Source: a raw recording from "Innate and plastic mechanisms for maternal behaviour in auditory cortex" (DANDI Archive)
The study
Pups away from the nest emit ultrasonic distress calls, and virgin female mice can learn to retrieve them while co-housed with a mother and litter. The authors imaged calcium in excitatory or inhibitory neurons of female auditory cortex during pure tones, recorded pup calls and tempo-morphed calls, to ask how much of the cortex's sensitivity to calls is innate and how pup experience and oxytocin shape it.

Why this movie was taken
It samples a pup-naive C57BL/6 virgin before co-housing; the same mouse was also recorded at later stages. Two-photon imaging in vivo shows a calcium indicator (type not recorded) in excitatory neurons; a cell brightens as calcium rises with firing. Pup calls with changed intervals between syllables were played, but sound times are not stored. One grey panel, 232 frames about 0.26 s apart, 0 to 59.14 s, cut from raw frames 282-515 of 820. Running mean of 3 frames (0.8 s) and slight smoothing blur fast events; contrast is fixed, gamma 0.7. Motion and bleaching are uncorrected, so shifts may mimic brightness changes. Scale and orientation are unknown. The clip was not chosen for its content and may be uneventful.

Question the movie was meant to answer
Which excitatory cells, if any, change brightness while morphed calls are played to a naive female, and when?

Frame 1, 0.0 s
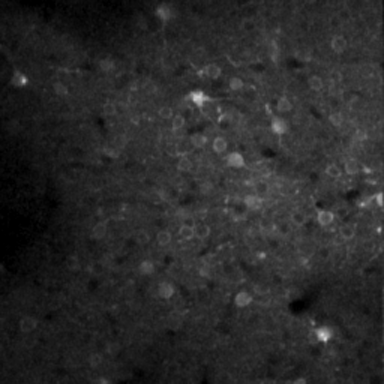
The movie looks into the auditory cortex of a living, pup-naive female, where excitatory neurons carry a calcium indicator. When such a neuron fires, calcium enters through voltage-gated channels and its soma brightens; pumps and buffers then clear the calcium more slowly than the spikes themselves, so each burst should appear as a quick rise and slower fade. These cells receive sound-driven input from thalamus and neighbouring cortex, held in check by local inhibition, and the experiment asks which respond to pup calls whose syllable timing has been altered, before any maternal experience.

Many somata are dim rings, because the indicator fills the cytoplasm around a nucleus that excludes it; this is typical of healthy, quiet cells. Several others are filled evenly, and a few are very bright, including one with processes radiating from its soma and one beside a dark gap that is probably a vessel. Filled cells may hold indicator in the nucleus after heavy expression, so their brightness need not mean firing. The surrounding neuropil glows faintly with dendrites and axons, while small dark spots are probably capillaries or unlabelled cells. A single frame gives only this baseline: activity must be judged by change within each cell.

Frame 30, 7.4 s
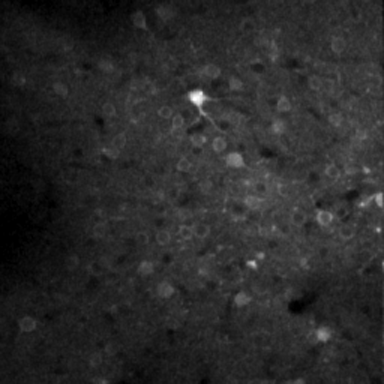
The star-shaped neuron fires strongly between about 4.1 and 5.1 s: its soma brightens sharply and its dendrites light up far into the neuropil, while neighbouring rings hold steady, which argues against a focus shift. Back-propagating spikes probably open calcium channels along the dendrites. The distant branches fade by 6.1 s but the soma is still bright, and it begins to rise again by 7.4 s. Thin dendrites usually clear calcium faster, having more membrane per volume, though continued firing also sustains the soma.

Other activity is sparse and staggered. One ring-shaped cell flares near 1 s, a lower-left edge cell peaks at 6.4 s and fades within about a second, and a soma near the top emerges just after 7 s. Brief neurite segments light up around 1.3 s, and a small process or cell brightens to 5.4 s, partly fades, then rises again at 7.4 s. The cell at the left edge dims over 5 s. That could be a decaying calcium transient, but the tissue was displaced slightly for the first 3 s, so loss of focus may contribute. Without sound times, call-evoked and spontaneous firing cannot be separated.

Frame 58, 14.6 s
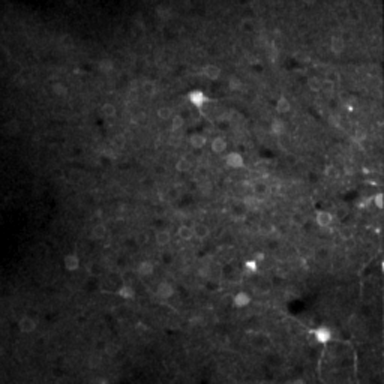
Two neurons flanking the probable vessel now fire one after the other. The evenly filled cell is steady until 10 s, flares by 11.0 s along with its neurites, then loses most of its extra calcium by 14.6 s: the fast rise and slow clearance of a burst. The second starts to brighten at about 11.2 s, with two descending dendrites lit by 11.8 s. It rises again from 12.8 s and stays bright to 14.6 s, so it fires in at least two steps. The neurites of the two cells appear to overlap, but a lag of nearly a second is far longer than a synaptic delay, so one driving the other directly is only a guess. Both transients show that a filled appearance does not rule out responsive calcium.

The star-shaped neuron fires again from about 7.5 s and keeps its dendrites lit until about 11 s, so repeated bursts probably keep its soma bright. The small bright process or cell peaks near 9 s, dims by 12 s and flares again from 14.1 s, so it is intermittent, not sustained. Between 13.5 and 14.6 s two further somata emerge in the lower left, one with a neurite. Most rings stay quiet.

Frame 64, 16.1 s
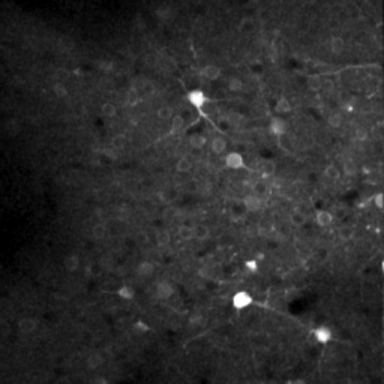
Several neurons now fire within about half a second of one another, and the surrounding neuropil brightens with them, unlike the more staggered activity before. The diffuse signal of many dendrites and axons is about 13% above its quiet level near 15.6 s, most strongly in the lower half of the field around the active cells. The evenly filled cell beside the vessel starts to rise at 15.4 s and is intensely bright by 16.1 s, with its neurites lit on both sides: its second burst in about 5 s. The lower-left neuron with a neurite rises again from 15.4 s. The star-shaped neuron follows from about 15.7 s, relighting its branched dendrites, as does a second evenly filled soma below it. A long neurite near the upper right appears at 16.1 s; its soma is not evident.

A neuropil rise together with several somata suggests shared input, perhaps a call or a spontaneous network event; the 0.8 s averaging blurs their exact order. In visual cortex, neuropil signals pool the processes of many neurons and follow stimuli more reliably than single cells [PMC5519560]. The filled cell's partner across the vessel does not join: its dendrites fade while its soma stays bright, so the two are not locked in a fixed sequence. Most rings remain quiet, so strong recruitment is still sparse.

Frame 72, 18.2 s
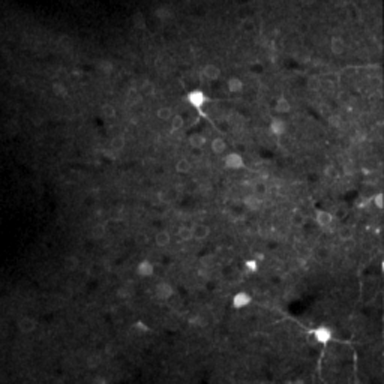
The partner neuron across the vessel now fires again, about two seconds after the evenly filled cell began its burst. Its soma had never dimmed much since its first burst, but it brightens further from 17.4 s, and by 17.9 s its dendrites, which had faded by 16.6 s, are lit again, including two descending branches. Meanwhile the filled cell steadily clears its calcium and its neurites fade. This qualifies my earlier remark that the pair has no fixed sequence: the same order has now occurred twice, though with a longer lag. Two repeats could be chance; differently timed sound responses or slow network activity are possible, but direct drive remains unlikely.

A new cell in the lower left fires: its soma, barely visible at 16.1 s, is bright by 16.9 s and fades slowly from 17.4 s. The neuropil peaks a second time at about 16.9 s, so this cell may share in a renewed wave of input, while its neurite-bearing neighbour is already dimming from 16.4 s. The star-shaped neuron's finer dendrites fade by 17.9 s while its soma stays bright, matching its previous bursts. Most rings remain quiet.

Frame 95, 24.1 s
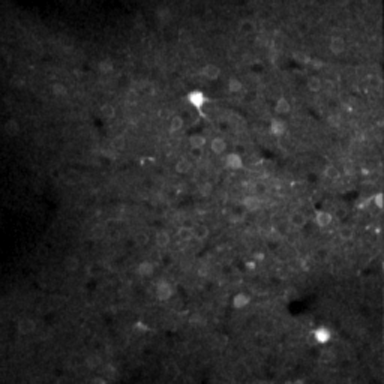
The network has one more clustered event before it settles. Near 19 s the neuropil is again about 14% above its quiet level, and several elements light up with it: the star-shaped neuron relights dendrites above and below its soma, two lower-left somata flare, the second evenly filled soma rises, and a branched neurite above the vessel appears, just after the long upper-right neurite returns at 18.7 s. The branch and one soma are gone by about 20.5 s and the other soma fades more slowly. Their shared onset with the neuropil favours true activity over a passing change of focus, and suggests a common input, sound-evoked or spontaneous.

Activity then thins out. The evenly filled cell beside the vessel dims steadily to a low plateau by about 22 s. Its partner's dendrites partly relight at 21.0 s and are nearly gone by 24.1 s. That modest second rise comes without a new burst in the filled cell, which weakens the idea of a fixed order. The star-shaped soma and, at times, the partner's look saturated, so slow decay or small bursts there could be hidden. The small bright process or cell, lit since 14 s, fades between 22 and 24.1 s. A weaker neuropil rise near 23.3 s recruits few somata, and a neurite fragment appears left of centre by 24.1 s. Most rings stay quiet.

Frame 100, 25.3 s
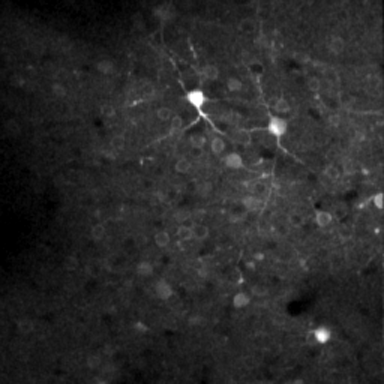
The star-shaped neuron and a neighbour that was dim at 24.1 s fire almost together. In both, proximal dendrites begin to brighten by 24.6 s, and by 25.3 s branches are lit above and below each soma. The neighbour's soma rises over the same interval, its first strong burst after only a modest rise near 17.4 s. Calcium probably enters these branches as spikes back-propagate. Shared input could recruit both, but the diffuse neuropil does not rise this time, unlike near 16 and 19 s, so any common drive is confined to a few cells, or the coincidence is chance. The averaging prevents ordering them or inferring that one drives the other.

A long neurite near the upper right also lights up from 24.8 s, as one did in the 16 s cluster, and another appears above the evenly filled cell by the vessel at 25.3 s. That cell and its partner show no clear burst, so the recruited group differs from the earlier one. Some rings sharpen while other small structures fade, so a slight focus shift may exaggerate these changes, but it hardly explains two branching trees lighting up together.

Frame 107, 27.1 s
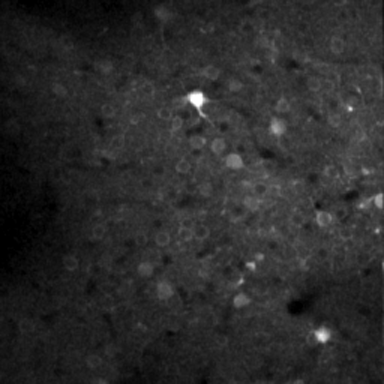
The two neurons that fired together now clear their calcium with no visible new burst, and their dendrites empty before their somata. Distant branches fade first, from 25.6 to 26.1 s. By 27.1 s the neighbour has lost nearly all its dendritic signal while its soma is only partly dimmed, and the star-shaped neuron keeps just a proximal stub. Nearby rings stay visible, so clearance explains this better than a focus change. The pattern fits faster calcium removal in thin processes, although the star-shaped neuron's saturated soma hides its own decay.

A soma near the top brightens along with its branching process, most clearly around 25.9 s, and fades by 27.1 s, so it probably fired slightly later. The neurite above the evenly filled cell strengthens until about 26.1 s without a clear rise in that soma; it may belong to another neuron or be a local dendritic event. As it fades, a small body beside it brightens, and a compact spot appears at upper right from 26.9 s. Activity is again sparse and staggered.

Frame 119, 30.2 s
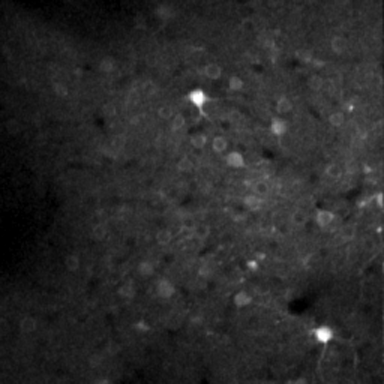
Two separate things happen: a broad neuropil rise, then a burst in the partner neuron alone. From about 27 to 29 s the diffuse signal of dendrites and axons climbs to roughly 12% above its quiet level, most strongly toward the upper right, where a compact spot is bright. A small lower-left cell brightens by 27.6 s and stays lit until about 29.2 s, a second lower-left cell flares near 28.2 s, and the small intermittent body near the filled cell peaks at about 28 s. The large neurons do not join, so this input, sound-evoked or spontaneous, drives only small or out-of-plane elements strongly.

The partner neuron across the vessel then fires, this time without the evenly filled cell. Its soma is steady until about 29 s, and by 29.7 s its two descending branches and a thin process running past the vessel are lit; the soma peaks near 30.4 s. The evenly filled cell stays at its low plateau throughout, so the earlier order was not obligatory and the partner probably has its own input.

The star-shaped neuron's dendritic stub thins with no clear new burst. Some rings change sharpness as the tissue begins to shift near 30 s, which may help reveal the partner's branches, but its soma brightening supports real firing.

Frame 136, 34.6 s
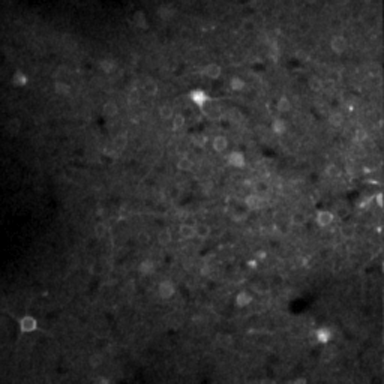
The lower-left edge cell fires again, more strongly than in its first flare near 6 s. It was only a faint ring through 34.0 s, but by 34.6 s its cytoplasm is bright and several processes radiate from it. Its nucleus stays darker, so calcium has risen in a cell that still largely excludes indicator from its nucleus. The cell at the left edge, bright in the opening seconds, returns in two steps, at 30.7 to 31.2 s and at 33 to 33.5 s, and is already fading. The tissue is displaced over these same seconds, as it was at the start, so part of this may be the cell moving into focus rather than firing. A soma near the top, seen briefly near 7 s, flares at 33.6 s and is fading too.

The partner neuron clears its burst: its descending branches are gone by 31.0 s and its soma dims steadily. The star-shaped neuron's branches relight modestly at 31.5 s, then fade, and its soma finally dims too.

Above the evenly filled cell, a thin neurite and a compact spot light up at 31.7 s and mostly fade by 33.8 s. That soma again shows no burst, favouring another neuron's process. Slight focus drift would not brighten the lower-left cell so selectively.

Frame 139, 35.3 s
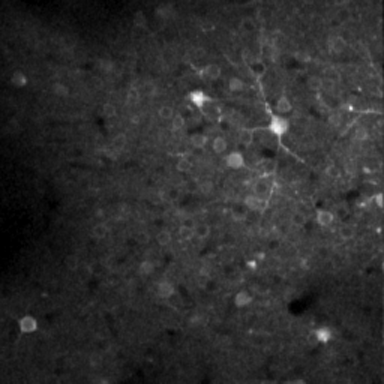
The broadest activation so far sweeps the field. The diffuse neuropil signal rises to about 19% above its quiet level by 35.1 s, most strongly to the right, while the lumen of the probable vessel stays dark and the vessel-flanking pair hardly changes, so this is not a uniform change in illumination. Many dendrites and axons must be taking in calcium together. Within it, the star-shaped neuron's neighbour, which burst with it at 25 s, fires strongly: its soma and lower dendrite begin to brighten at 34.8 s, and by 35.3 s the soma is intense and a long branching trunk, side branches and descending processes are lit. Back-propagating spikes probably carry calcium entry through this tree.

A forked neurite at the right edge lights up from 34.8 s, as do short segments on either side of the star-shaped neuron, whose soma shows no clear new rise. The small intermittent body and the lower-left edge cell rise with the neuropil. Shared input is therefore more plausible here than in any earlier cluster, whether a call or a spontaneous network event.

The edge cell's processes fade after 35.1 s while its soma stays bright and its nucleus looks less dark, as expected if nuclear calcium rises later than cytoplasmic calcium. Quiet rings show no matching change in their nuclei.

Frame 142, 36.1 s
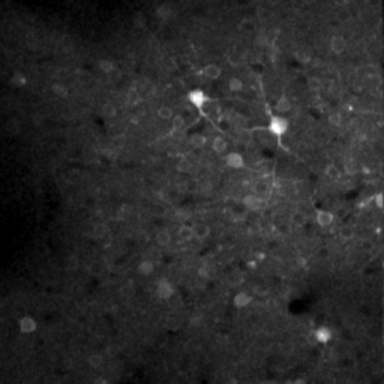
The star-shaped neuron now fires as its neighbour's burst passes its peak. Its descending dendrites begin to brighten at 35.8 s, and by 36.1 s they form a clear fork with a long branch reaching into the neuropil, while its soma brightens too. The short segments lit beside it earlier fade as its own branches rise, so they probably belonged to other neurons.

The neighbour's tree is brightest around 35.3 to 35.6 s, then empties from its distal ends: the upper branches and side twig fade, and the lower oblique dendrite shrinks toward a proximal stub. Its soma stays intense, repeating the dendrite-first clearance seen in earlier bursts.

The forked neurite at the right edge also fades, and the lower-left soma dims. The star-shaped cell lags its neighbour by about a second, so common input with different response latencies is possible, as is independent firing; synaptic drive from one to the other remains unproven.

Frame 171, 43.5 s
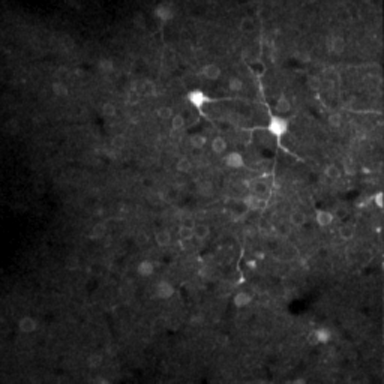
The large neurons now fire in turn, first the star-shaped cell, then a neuron near the top, then the neighbour. The star-shaped neuron's burst peaks near 37 s and fades; it fires again from 41.0 s, relighting branches above and below its soma by 41.5 s. The top neuron follows: its branched dendrites are lit at 42.2 s and have largely faded by 43.5 s, while its soma stays bright. A lower-left soma and the small intermittent body brighten at about the same time. Finally, between 42.7 and 43.5 s the neighbour's soma and whole visible tree brighten, its third strong burst, relighting the same upper trunk, side branch and descending dendrites as before, as expected if spikes back-propagate along a fixed arbor.

The neighbour had cleared its previous burst in the usual order, with dendrites nearly empty by 37.4 s and the soma much dimmer by 38.7 s. A weaker rise at 39.9 s reaches mainly the proximal branches, probably reflecting fewer spikes. The lower-left edge cell flares from 38.7 s and peaks near 39.4 s, as the neuropil rises about 8%, so these may share an input.

By 43.5 s, neurites at the upper right and above the evenly filled cell are lit again without a rise in that soma. Their recurrence suggests a loosely shared input, but sound-evoked and spontaneous firing remain indistinguishable.

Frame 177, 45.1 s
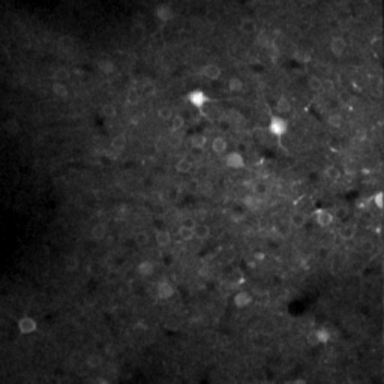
The star-shaped neuron's neighbour stops its strong burst and clears calcium quickly from its dendrites. After 43.8 s the long descending branch and upper trunk fade, and by 45.1 s only faint proximal stubs remain while the soma stays bright. The star-shaped neuron's branches shorten in parallel, and the upper-right neurites vanish by about 44.3 s. The process above the evenly filled cell shrinks to a small spot, with no clear rise in that soma. The soma at the right edge fires too, brightening from 43.3 s to a peak at 44.0 s and then fading, just behind the neighbour.

As these signals fall, a different set becomes active. The neuropil rises about 9% to a peak near 44.8 s; the lower-left edge cell brightens from 44.3 s around a darker nucleus, a smaller response than the neighbour's and 5 to 6 s after its previous flare; and from 44.5 to 44.8 s several short segments and spots light up across the neuropil to the right of the neighbour. Their near-simultaneous onset suggests branches of one or a few active neurons crossing the focal plane, perhaps driven by the same input as the edge cell. The large neurons do not join, and most rings remain quiet.

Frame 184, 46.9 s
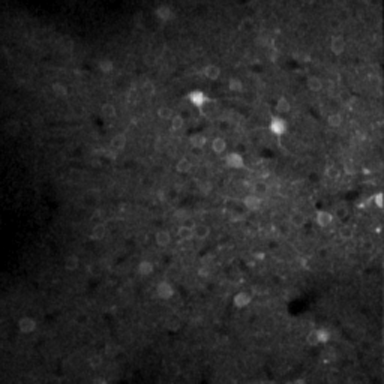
The network quiets, with calcium clearing from recently active cells and no strong new burst; the diffuse neuropil signal also sinks from its peak at 44.8 s to a low near 47 s. The lower-left edge cell stays bright until about 46 s, then dims over the next second and loses its short processes, leaving only a faint soma at 46.9 s. Its flare was therefore a brief event. The star-shaped neuron and its neighbour also dim, keeping bright somata and proximal stubs.

The short segments to the right of the neighbour fade together, mostly between 45.3 and 46.1 s, though one spot lingers longer. Their shared onset and decline fit branches of one or a few neurons clearing calcium. Nearby rings change their outlines around 46.1 s, and a diffuse soma below the neighbour becomes clearer; a slight focus shift could do this, but the falling neuropil around them also makes quiet cells stand out.

The right-edge cell's process becomes more continuous from 46.3 s, but without a clear new soma rise this is weak evidence of firing. The vessel-flanking pair stays out.

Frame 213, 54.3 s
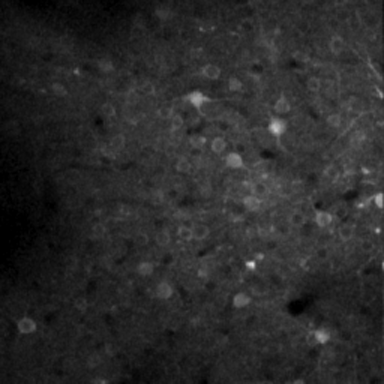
Small, brief groups take over while the large neurons fall quiet. Near 48.6 s a branched dendrite with a bright spot lights up above the vessel, together with long fibres at the upper right; the dendrite peaks then and fades over 2 to 3 s. The same fibres light again at 53.8 s, this time without that dendrite, so they belong to a different neuron or receive additional input. Segments near the right-edge cell peak alone at 50.4 s.

The lower-left edge cell fires repeatedly. It flares to a peak at 49.9 s, rises again more weakly at 51.7 s, dims by 53 s and brightens once more from 54.2 s with a short process. The neuropil rises slightly near 50 and 54.5 s, as it did with the flares near 35, 39.5 and 45 s, so this cell probably follows a network input, whether sound or spontaneous. The gaps between its flares vary from about 2 to 6 s, so no regular rhythm is shown.

The star-shaped neuron and its neighbour clear calcium with no strong burst, revealing decay that saturation had hidden, with small rises near 52 to 54 s. The small intermittent cell above the evenly filled one brightens again from 49.4 s and peaks near 53.0 s, while the filled soma stays steady. The partner neuron rises modestly at 54.3 s. Most rings stay quiet.

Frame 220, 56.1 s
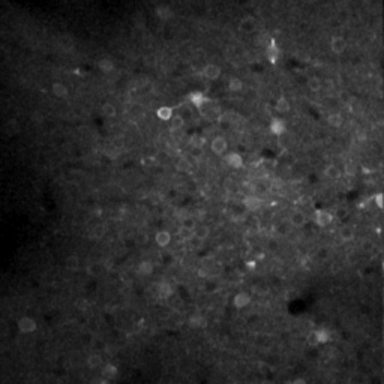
A broad wave of calcium crosses the neuropil and two quiet ring-shaped neurons fire within it. The diffuse signal climbs from about 55.5 s to roughly 14% above its quiet level at 56.1 s, strongest in the centre of the field rather than to the right as at 35 s, so different inputs or groups of processes are engaged. The ring beside the star-shaped neuron is still faint at 55.6 s, but its cytoplasm is intense by 56.1 s around a still-dark nucleus, as expected when spikes admit calcium into a cell that largely excludes indicator from its nucleus. A process between it and the star-shaped soma brightens with it and is probably its dendrite; the apparent contact does not prove a synapse, and the star-shaped cell shows no burst. A second ring near the middle of the field rises more modestly at the same time.

A soma near the top precedes them: short processes at its two poles are bright from 55.3 s, peak around 55.8 s and outshine its body. This may be dendritic calcium entry, or a focal plane that only grazes the soma.

Meanwhile the lower-left edge cell dims by 55.5 s, ending its flare, and the upper-right fibres fade. Shared drive, sound-evoked or spontaneous, is the simplest reading of a neuropil wave with nearly synchronous somata.

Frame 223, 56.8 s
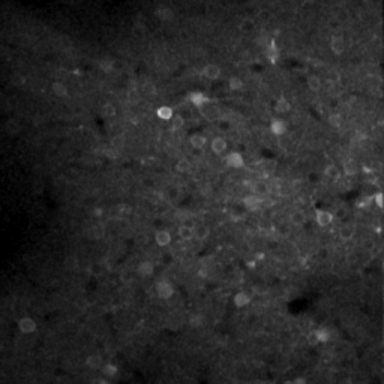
The ring-shaped neuron beside the star-shaped cell reaches the peak of its burst and starts to recover. Its soma still rises from 56.1 s to a maximum at about 56.6 s and is dimmer by 56.8 s, while the process running toward the star-shaped cell fades, mostly after 56.3 s. Its nucleus brightens relative to its cytoplasm: from under two thirds of the cytoplasmic signal at 56.1 s to about three quarters at 56.8 s. Nuclei of nearby quiet rings show no such lasting change, which favours calcium reaching the nucleus late over a shift of focal plane, assuming some indicator is there. In hippocampal neurons, calcium crosses the nuclear envelope freely [PMC1950097].

The wave in the neuropil subsides over the same half second. Quiet rings and a thin process below the star-shaped soma then stand out better against the darker background, so I would not read that clarity as firing; slight focus drift may add to it.

The second ring near mid-field, the small intermittent cell above the evenly filled one, and the lower pole of the top soma all dim, as calcium clears. No new strong burst is evident.

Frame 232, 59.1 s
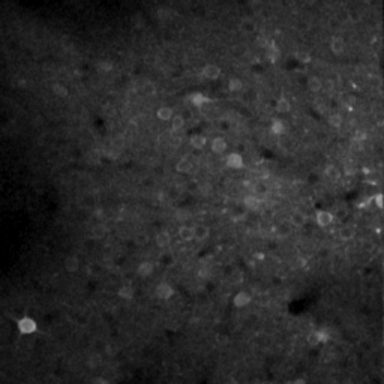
The lower-left edge cell fires its strongest burst in the closing seconds, while the ring-shaped neuron beside the star-shaped cell clears its calcium. The edge cell starts to brighten by 57.3 s, by 57.9 s its cytoplasm is intense and several short processes radiate from it, and it peaks near 58.6 s. It stays bright to 59.1 s, while its nucleus rises from about 0.6 to 0.85 of the cytoplasmic signal, the same delay seen in its earlier flares, as calcium spreading inward and clearing slowly there would cause. This onset comes only about 3 s after the last, another irregular gap.

The ring beside the star-shaped cell fades from 56.8 s toward its quiet level, which it has nearly reached by 59.1 s. As it fades, its nucleus comes to look almost as bright as its cytoplasm near 57.3 s before the contrast returns, so the nuclear signal lags in this cell too. That return supports a true transient within a few seconds. Two compact spots at the right emerge from 57.6 s, peak near 58.4 s and dim, probably neurites of unseen cells.

Several other rings and small bodies sharpen or fade, probably with focus drift. Recruitment of somata stays sparse to the end, and its link to the calls remains unresolved.

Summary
Excitatory neurons in auditory cortex report firing through calcium: spikes open voltage-gated channels, the soma brightens and dendrites often follow, then pumps and buffers clear the load over seconds. Here a few neurons fire repeatedly while most ring-shaped cells stay quiet, as in the sparse responses recorded electrically in rat auditory cortex [PMC2214813].

The star-shaped neuron bursts near 5, 8–11, 16, 19, 25, 36 and 41 s, with weaker events between, then slowly dims. The evenly filled cell by the probable vessel bursts near 11 and 16 s; its partner follows near 11–14 and 18 s, then fires without it at 30 s. The star-shaped cell's neighbour bursts near 25, 35 and 43 s. The lower-left edge cell flares near 6, 35, 39.4, 45, 50–52, 54.8 and 58 s. A ring beside the star-shaped cell fires once, near 56 s. Around them, the diffuse neuropil signal rises in brief waves, about 12–19% above its quiet level near 16, 19, 28, 35 and 56 s and more weakly between, with a different spatial pattern each time.

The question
The movie answers this partly. It shows clearly which cells change: the star-shaped neuron (peaks near 5, 16, 25, 37, 41.7 s), its neighbour (25.3, 35.6, 43.8 s), the vessel-flanking pair (11.0, 14, 16.1, 18, 30.4 s), the lower-left edge cell (6.4, 35, 39.4, 45, 50, 54.8, 58.6 s), the small intermittent cell above the filled one (longest from 14 to 22 s) and the ring beside the star-shaped cell (56.6 s). Selective rises with lit dendrites, while nearby rings hold steady, argue for firing rather than drift. Fainter cells are less certain, because the tissue shifts slightly in the first 3 s and from 30 to 35 s, and saturation hides small bursts. The neuropil waves are the best candidates for shared input, but they show no clear period. The movie cannot show whether morphed calls evoked any event: sound times are absent, and one naive session offers no comparison with experience.

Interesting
1. Two kinds of cell coexist. Onsets in the edge cell and the small intermittent cell fall with neuropil waves more often than shifted timing predicts; bursts of the star-shaped neuron, its neighbour and the vessel pair do not, overall. The first may follow common input and the second their own. I am fairly sure of the pattern, not of its cause. Sound times, silence and arousal measures would test it.

2. The active group turns over, but not completely. The star-shaped cell is bright at 24 s and dim by 59 s, while the edge cell, after one flare at 6 s, fires often only from 34 s. In another naive recording of the same field, the star-shaped neuron, its neighbour and the partner are strongly active again, the evenly filled cell shows no burst, and a ring silent here fires. Persistent excitability in a few cells is likely. Longer recordings would test it.

3. Dendrites lose signal before somata: after the 35 s burst the neighbour's dendrites halve in about 1 s, its soma in about 2 s. Nuclei lag the other way: in the edge cell and the bright ring, the nucleus rises from roughly 0.6 to 0.9 of the cytoplasmic signal over 1–2 s after the peak, while quiet rings stay constant. This could carry activity signals toward transcription. I am fairly sure of the lag, less that free calcium, rather than indicator distribution, sets it. A nuclear-targeted indicator imaged in volume would test it.

